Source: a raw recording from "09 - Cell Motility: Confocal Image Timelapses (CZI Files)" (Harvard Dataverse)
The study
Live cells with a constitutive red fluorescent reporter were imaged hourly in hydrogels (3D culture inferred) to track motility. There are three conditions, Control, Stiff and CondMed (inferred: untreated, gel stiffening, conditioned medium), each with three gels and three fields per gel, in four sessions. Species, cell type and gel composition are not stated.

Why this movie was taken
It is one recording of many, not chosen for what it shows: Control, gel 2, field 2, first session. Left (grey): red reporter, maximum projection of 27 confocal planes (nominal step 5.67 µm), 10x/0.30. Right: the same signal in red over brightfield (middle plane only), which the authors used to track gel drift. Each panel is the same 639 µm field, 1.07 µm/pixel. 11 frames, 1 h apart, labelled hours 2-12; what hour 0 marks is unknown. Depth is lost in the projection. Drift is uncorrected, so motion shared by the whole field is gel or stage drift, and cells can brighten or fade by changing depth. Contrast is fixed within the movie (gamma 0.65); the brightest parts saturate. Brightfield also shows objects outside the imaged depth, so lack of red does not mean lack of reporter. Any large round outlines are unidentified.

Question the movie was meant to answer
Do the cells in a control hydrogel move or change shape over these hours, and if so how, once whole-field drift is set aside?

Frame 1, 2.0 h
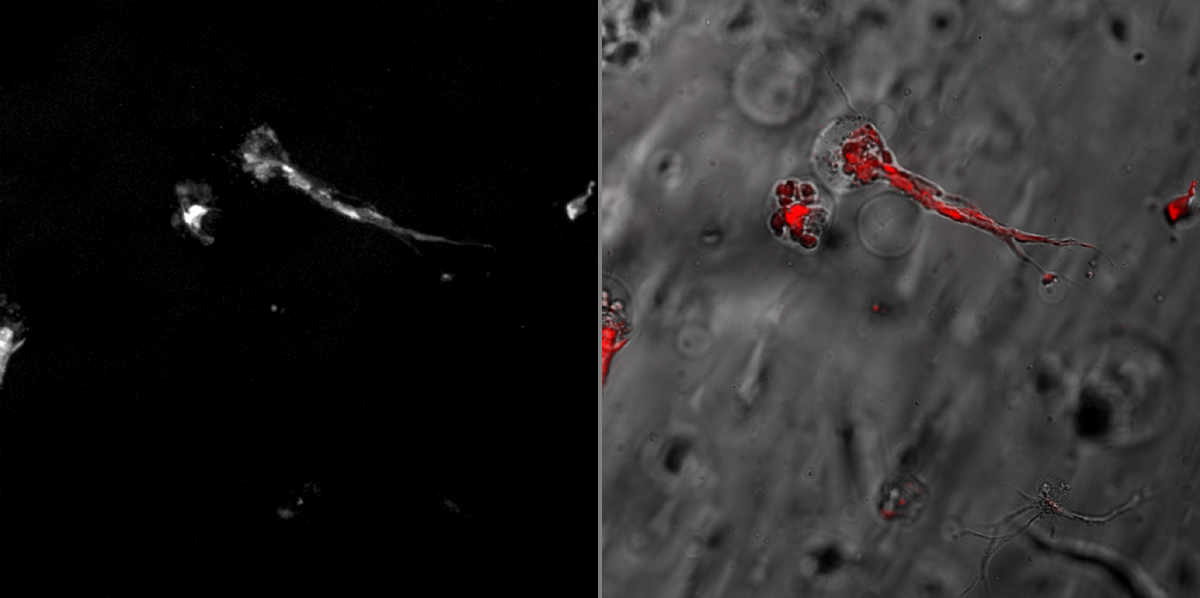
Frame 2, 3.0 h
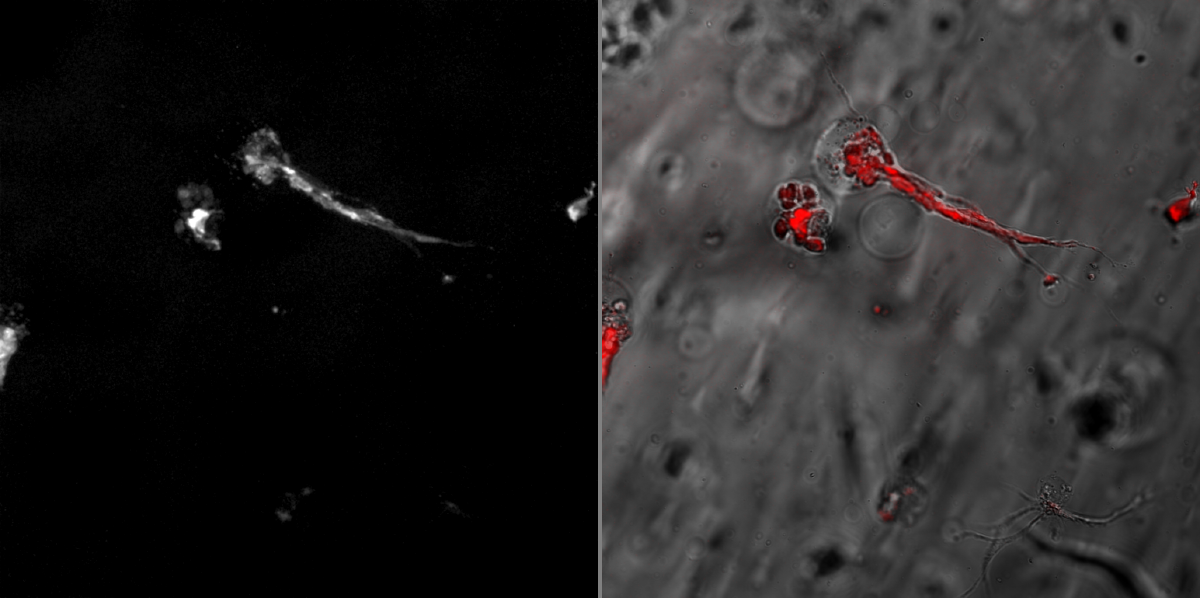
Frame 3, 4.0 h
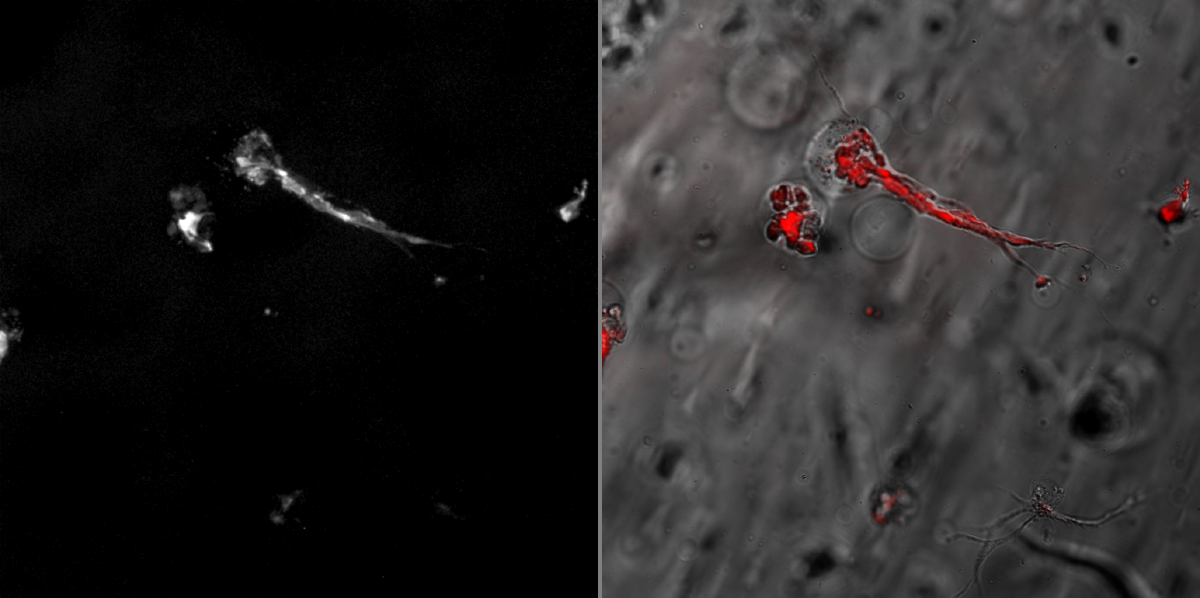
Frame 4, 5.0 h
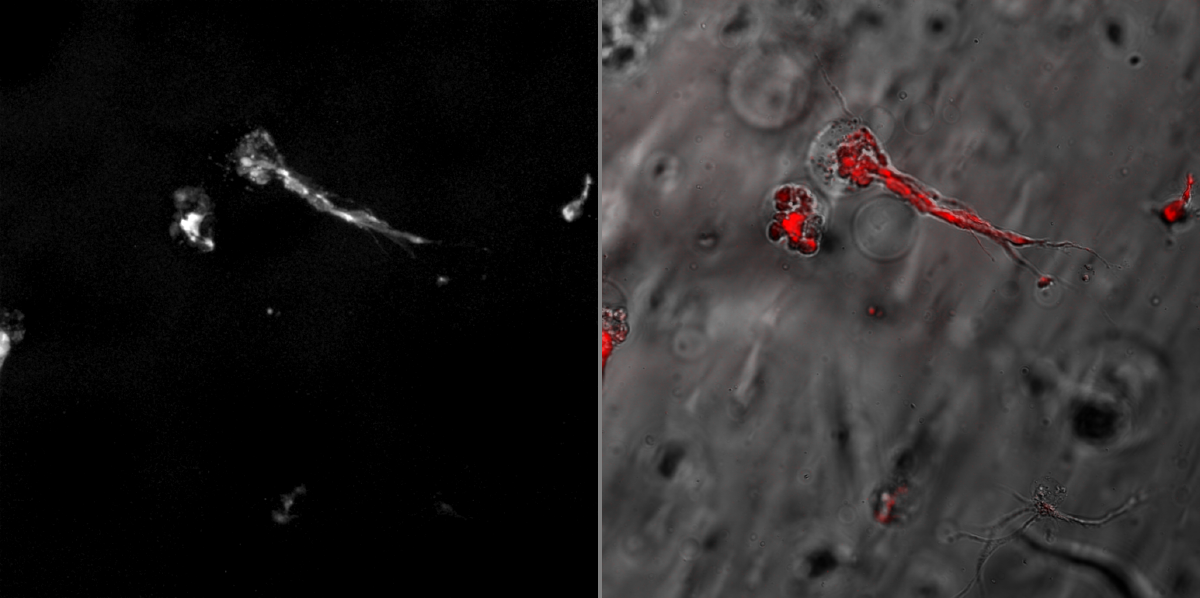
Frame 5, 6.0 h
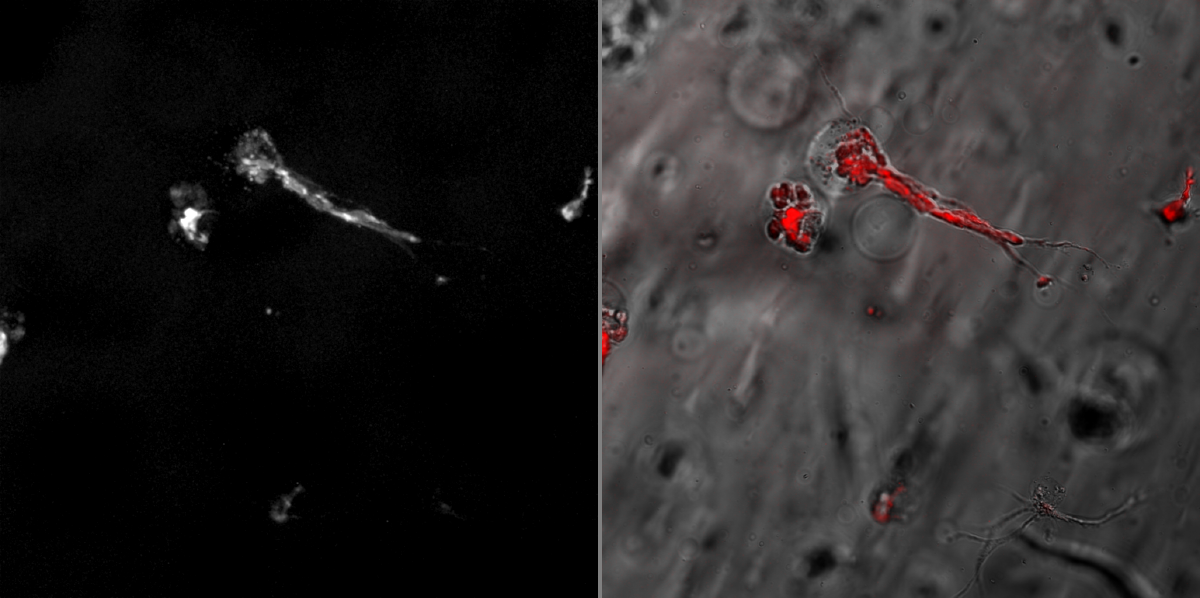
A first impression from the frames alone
Several cells wrap reporter around rounded, reporter-poor regions. Seen: the compact cell's lower arm and thin opposite process curve around the same dark rounded region, and this geometry is recognisable through most of the movie. The dim body makes a rim around a dark interior at 10-12 h, and the left-edge cell shows a looped rim at 11 h. The notes treat these separately. Known: large vacuoles, engulfed cells and contact with spheres can all push cytoplasm into a crescent. Inference: a shared cause is possible, such as vacuolation, cell-in-cell structures, or cells following the surface of unlabelled spheres or gel voids. If the crescent is guided by a surface, the repeated protrusions of the compact cell would be guided wrapping and not failed migration.

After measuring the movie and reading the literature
One bright cell cups a dim, grainy body
In one of the three places examined, a brightly labelled cell stays curved about halfway around a dim, grainy body for all ten hours; the body looks more like another cell or its remains than an empty hole or smooth bead, but what it is was not tested.

The decisive tests, a z-stack rendering and nuclear, membrane and death stains, could not be run. A frequency test was tried and failed, because the measure scored ordinary branched cells as rings. The shared cause proposed by the first reader is therefore unsupported, and what follows concerns mainly one cluster.

Of the three bodies named, one keeps a crescent in 11 of 11 frames. The 'compact cell' is in fact a cluster of dim lobes, one very bright cell and a dark grainy region. The bright cell's inner edge and two processes outline about half a circle, 180-235 degrees at 11-17 um radius, with no trend to closure. By eye the lower arm usually leaves along the tangent and curls around the region most clearly at 10 h, which speaks against steady guided wrapping.

The dark region is grainy in brightfield in every frame, close to the neighbouring lobes and far above empty gel or the smooth round outlines. A halo control weakens this somewhat: the region exceeds the typical texture just outside the cluster, at 8-12 px, by about 2-5 times, but not its upper tail. Smooth spheres and voids remain unlikely. A low-reporter or dying neighbour, or its remains, fits best, but that is inference. Faint red inside may be haze from the bright cell, and a maximum projection could set an arm and a body at different depths side by side.

The dim body is a separate story: patches become a strand and then, in 3 of 11 frames, a rim partly filled with faint reporter. It changes in brightfield more than its neighbours do, so whole-field drift is not the cause; local tilt or depth change may be. The left-edge loop is clear in 1 of 11 frames, holds grainy material, and is cut by the field edge.

In 2 of 5 other movies there is one clear rim-like object each. The Control gel 1 coat first appears during a whole-field refocus, so its onset is probably optical. The conditioned-medium cell has shifting dark areas and looks more like vacuoles or an enclosed body. Three movies show no clear rim.

The record does not mention any of this and no source paper was found. Wrapping and engulfment of a neighbour has been filmed before (PMC3409234); entosis and corpse clearance are also known. What is left is a single steady, unclosed half-cup in a gel: real in projection, ordinary in kind, unexplained in cause.

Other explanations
1) Projection overlap or depth change: compact body about 0.12; rim onset in the dim body about 0.3. A maximum projection of 27 planes can place an arm and a body at different depths side by side. In Control Gel1 Image1 the coat first appears as the whole field refocuses between frames 3 and 4 (outline sharpness 14.1 to 21.2), so its onset is likely a focus artefact. 2) Active engulfment (efferocytosis, entosis, cannibalism): about 0.12. For: cup with thin processes. Against: no closure in 11 of 11 frames. 3) Vacuoles or reporter-excluding compartments: about 0.1 for the compact body; higher for the CondMed ring cell, and about 0.25 for the dim body. Against in the compact body: grainy interior and visible brightfield boundary between bright cell and region. 4) Smooth sphere or gel void: about 0.06. Against: texture, subject to the fringe caveat; no examined rim in this movie follows a large outline. 5) One shared cause for all three: not supported; persistence, contents and time course differ.

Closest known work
Nearest opened: PMC3409234, LIP-expressing MDA-MB-468 cells filmed wrapping membrane around and engulfing labelled neighbours. Same: a bright cell curving around another body. Different: two labels, full engulfment, dish culture, known cell. Left as new: only one instance of a steady, unclosed half-cup in a 3D gel around an unidentified body. PMC10907354 (opened): entosis review; crescent is the outer nucleus and the inner cell is enclosed. PMC5712531 (opened, abstract passage only matched): fibroblasts and epithelia can clear apoptotic cells; here no death marker. PMC9980292 (opened passages): lung fibroblasts in synthetic gels with conditioned medium; similar kind of experiment, not shown to be this study. PMC10497540 (not opened, abstract): protrusions coil around fibres. PMC7788919 (not opened, abstract): sorting in mixed aggregates.

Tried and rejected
Internal reporter as proof of a labelled body: haze of similar size elsewhere. Coverage census as frequency test: scored ordinary elongated cells up to 352 deg. Coat onset in Control Gel1 Image1 as behaviour: coincides with refocus. Automatic arm-tip tracking: failed in frames 1-5. Dim-body circle fits in frames 1-7: unstable, radius up to 100 um. Raw brightfield SD: no difference from a local background contaminated by halo (16 against 17); replaced by high-pass SD. Halo control for texture: favourable against the median, not against the upper tail. One 'gel' point in a check lay on a cell, and CondMed gel points in a check were mixed (1.5-26), so neither is used.

